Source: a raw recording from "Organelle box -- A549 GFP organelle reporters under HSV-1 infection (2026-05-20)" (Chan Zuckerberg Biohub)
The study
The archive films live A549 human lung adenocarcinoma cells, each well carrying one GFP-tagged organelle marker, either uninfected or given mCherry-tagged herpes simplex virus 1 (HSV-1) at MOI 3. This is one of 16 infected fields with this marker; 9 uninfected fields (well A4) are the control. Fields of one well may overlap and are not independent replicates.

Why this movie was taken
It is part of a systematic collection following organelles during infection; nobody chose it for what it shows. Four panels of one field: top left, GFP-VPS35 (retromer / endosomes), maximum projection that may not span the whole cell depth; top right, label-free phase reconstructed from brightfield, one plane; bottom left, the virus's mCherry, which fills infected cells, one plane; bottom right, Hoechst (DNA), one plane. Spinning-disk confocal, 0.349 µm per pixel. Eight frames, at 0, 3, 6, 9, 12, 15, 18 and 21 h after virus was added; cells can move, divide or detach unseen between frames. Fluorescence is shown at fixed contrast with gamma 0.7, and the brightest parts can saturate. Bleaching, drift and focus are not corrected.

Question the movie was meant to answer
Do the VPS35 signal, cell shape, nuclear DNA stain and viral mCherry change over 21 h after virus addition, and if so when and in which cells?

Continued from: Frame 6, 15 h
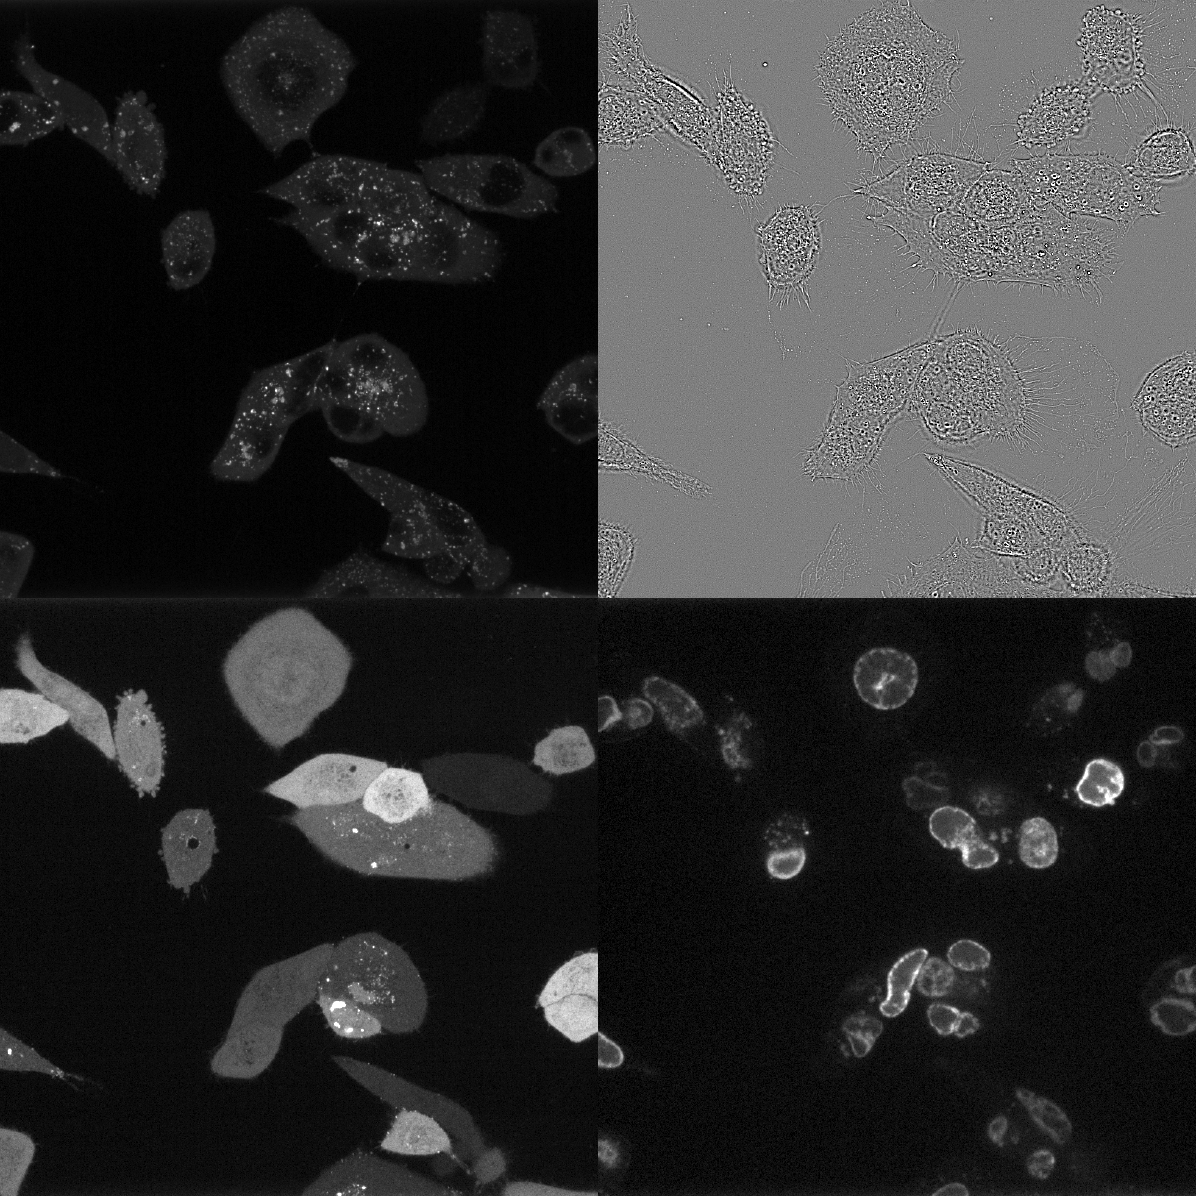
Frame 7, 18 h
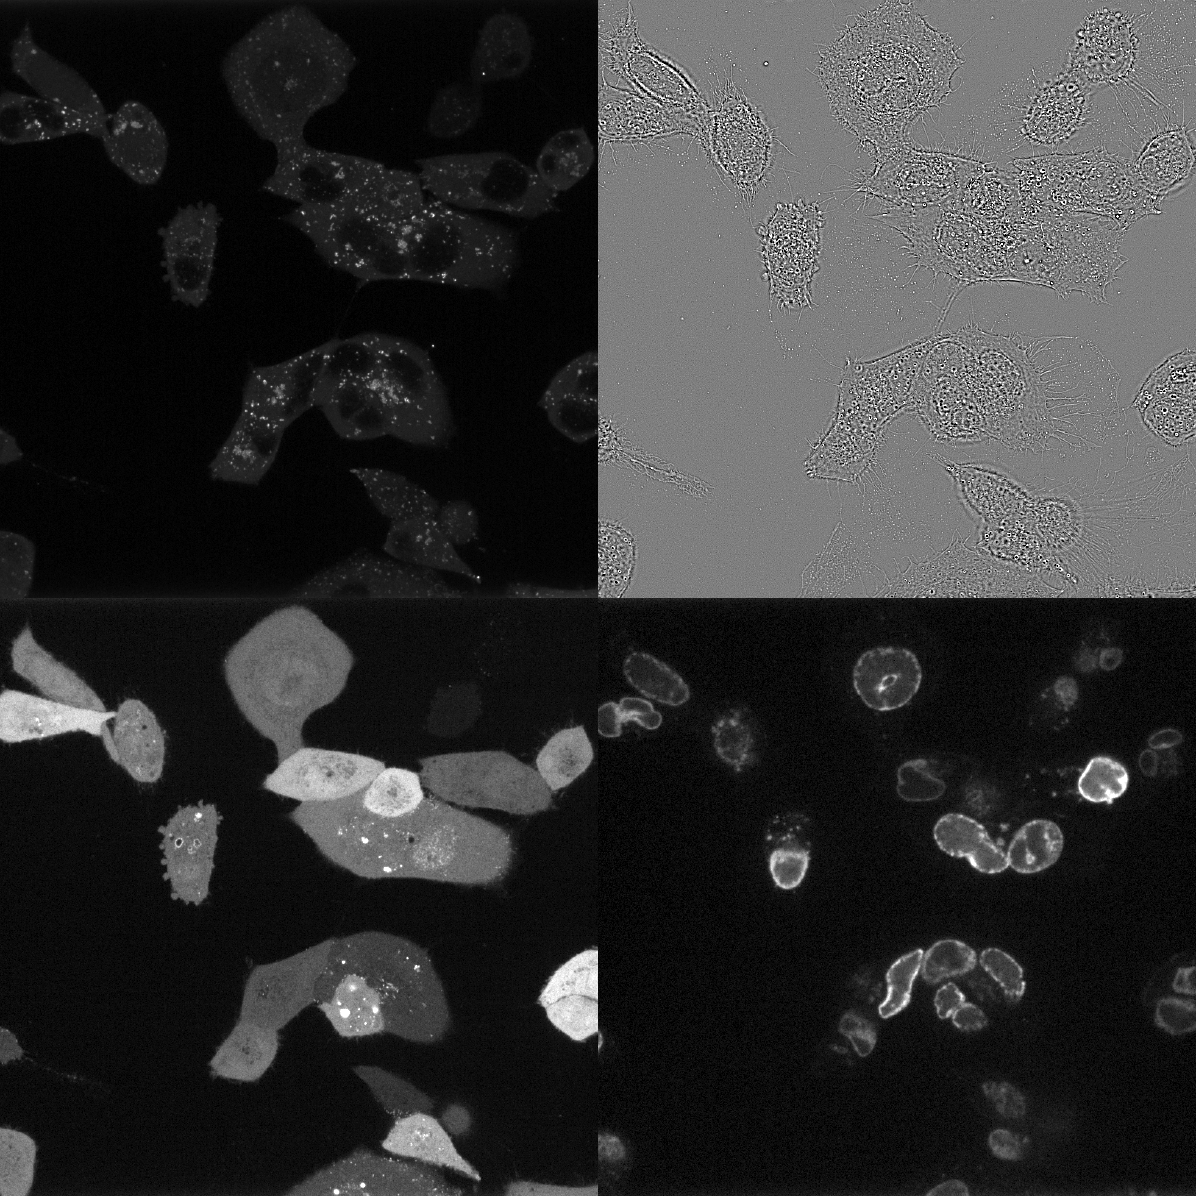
Late responders are still joining the infection while the early cell has plateaued. The cell right of the central one now expresses mCherry clearly, after its nucleus had already turned rim-bright, which strengthens the view that chromatin remodelling preceded strong reporter expression there. One of the dark upper-right cells faintly crosses threshold.

The large upper cell holds its mCherry steady and pushes a broad process onto the central group, so its motility machinery still works. Its VPS35 puncta become sparser and dimmer while neighbours keep theirs. That argues against simple bleaching and suggests retromer leaving endosomes or endosomes changing, though local focus could contribute.

Surface blebbing proves reversible: the knobbly spindle cell smooths out, while the cell left of centre blebs more and shows mCherry-rimmed vacuoles, perhaps swollen endolysosomes. In the central cell, mCherry speckles now overlie the right nucleus; one plane cannot tell intranuclear assemblies from perinuclear vesicles. Its shared, uninterrupted mCherry persists, still consistent with fusion.

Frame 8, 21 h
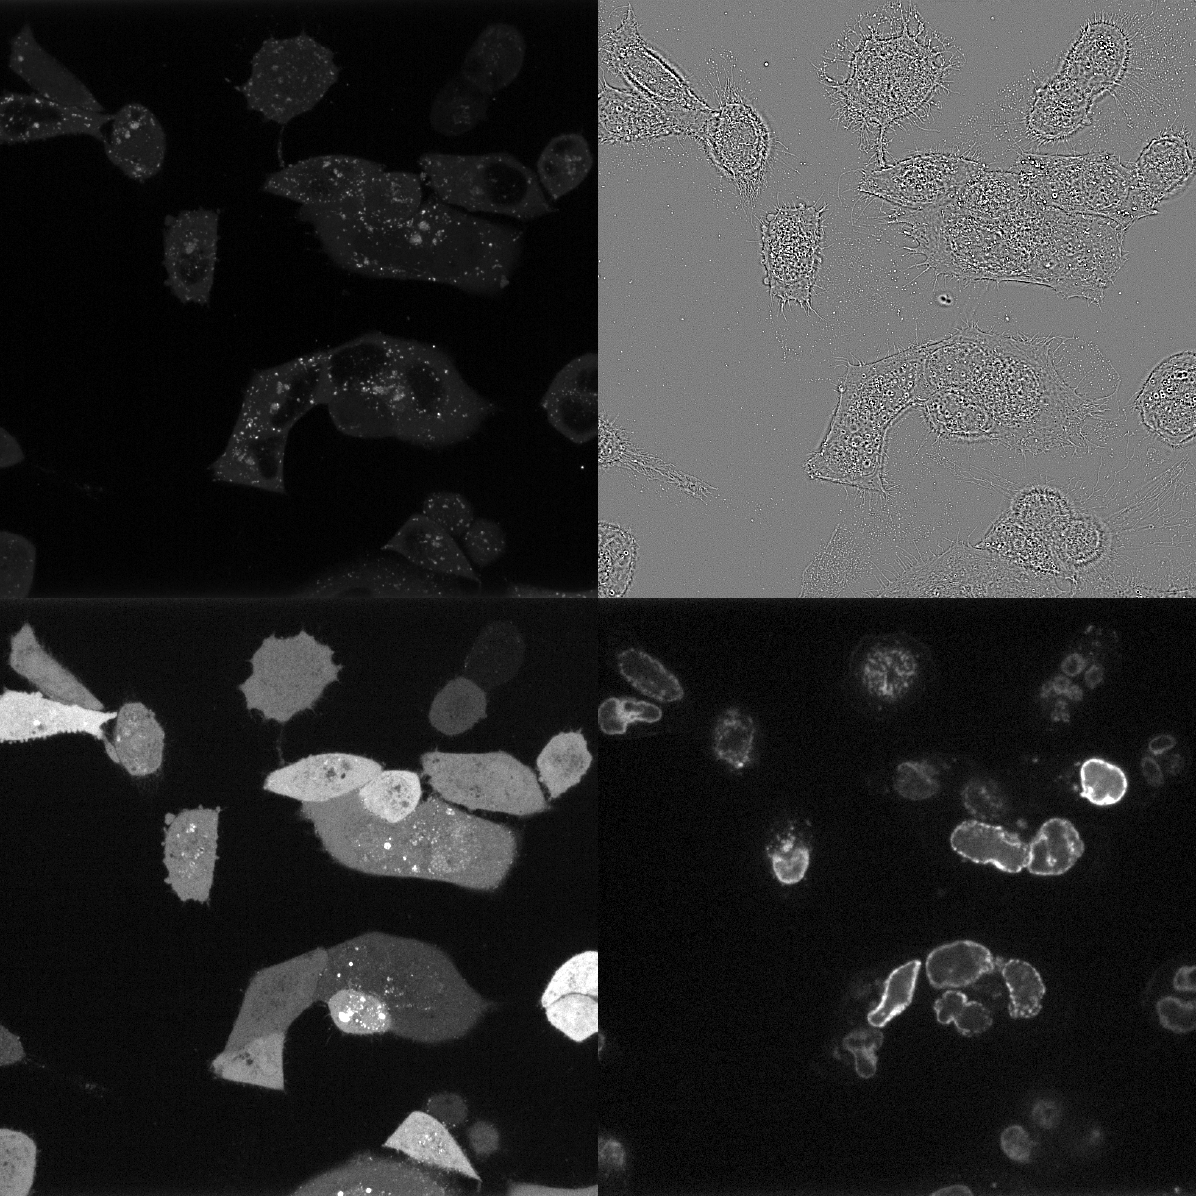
The early-infected large upper cell has now lost its hold on the substrate. Its body contracts to a spiky disc less than half its 18 h area, leaving fibres where its edge was and a thin tether to the central group, probably because adhesions fail under actomyosin tension. Its DNA looks mottled and the nuclear outline disappears from the mCherry, but a rising nucleus cut near its surface would look the same, so envelope breakdown is unproven. Its VPS35 puncta sit closer together only because the cell has shrunk: they are no more numerous than at 18 h, so the earlier loss has not reversed.

The central cell now has fewer, dimmer VPS35 puncta and a few enlarged bodies, while mCherry granules multiply around its nuclei. Uninfected A4 cells keep their puncta over these hours, so bleaching alone is unlikely; host shutoff, focus or retromer leaving remodelled endosomes could each contribute. The late responder to its right keeps its puncta, so the loss is uneven.

Late responders keep advancing: the cell right of centre brightens, the lower upper-right cell expresses clearly, and its partner is faint. The dim spindle beside the bright lower cell has apparently rounded up.

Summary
Retromer keeps cargo recycling from endosomes, while HSV-1, in other work, takes over the nucleus to make viral DNA. At 0 h these cells were spread and joined, with many VPS35 puncta and no detectable mCherry. By 3 h they had pulled in and separated, before any reporter appeared. At 6 h a minority expressed mCherry, and the earliest nuclei showed DNA rims or voids. Expression spread to most cells by 12 h; the large upper cell then plateaued while late responders kept rising and the last upper-right cell stayed faint to 21 h. Host DNA moved to the nuclear edge in more cells between 12 and 21 h, probably displaced by replication compartments, whose growth accompanies such displacement in other cells [PMC6832731]. Shape changes were not one-way: the large upper cell contracted, re-spread from 9 h, then contracted again by 21 h. VPS35 puncta thinned over the field, most in the large upper cell, but endosomal retromer persisted.

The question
The movie answers most of this, within one infected well and one control well. mCherry goes from none at 0 and 3 h, to a few cells at 6 h, most by 12 h and nearly all visible cells by 21 h. Nuclear DNA becomes rim-like at 6 h in the strongest expresser, by 9 h in the large upper cell, and at 15–21 h in the central and right-hand cells; median rim-to-core staining does not rise this way in A4. Cell cover falls from 60% of the field to 48% at 3 h and 25% at 21 h, whereas two A4 fields fill in from 61–64% to 84–85%. Retraction therefore goes with the infected well, although it precedes mCherry and some cells re-spread. VPS35 puncta per cell area roughly halve by 21 h here and fall more in a second infected field, against a drop of about 10–20% in A4, mostly by 6 h. Bleaching alone does not explain that, but host shutoff, altered endosomes, focus and cell thickness remain possible, and some cells keep their puncta.

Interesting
First, the central cell has two nuclei in one even mCherry compartment from 12 to 21 h. As they joined, the Hoechst-bright nucleus lost about half its stain and the other nearly doubled, while a separate bright nucleus nearby did not dim. This is probably HSV-1-driven fusion; confidence is fairly high. Even mCherry alone would be weak evidence, since the two cells of the elongated lower body matched at 12 h and then diverged across a border. A membrane marker, mixed differently labelled cells and faster imaging would test it.

Second, the nucleus right of centre becomes hollow and rim-bright at 15 h while mCherry is faint. In another field of the well, a similarly bright nucleus shows voids at 9 h with mCherry barely above background. Chromatin remodelling may precede strong reporter expression, so reporter-low cells are not necessarily uninfected. Staining for ICP4 and ICP8, with a viral polymerase inhibitor, would test the cause.

Third, mCherry granules form in some cells from 6–9 h. The dim lower cell had them at 9 h, when the small neighbour it later wraps was equally faint, and a lone spindle at the left edge had them too. They are therefore more likely the cells' own aggregates or lysosomal deposits than material taken from the bright neighbour. Confidence is moderate. LAMP1 labelling, Z-stacks and co-culture with donor-labelled cells would distinguish these.

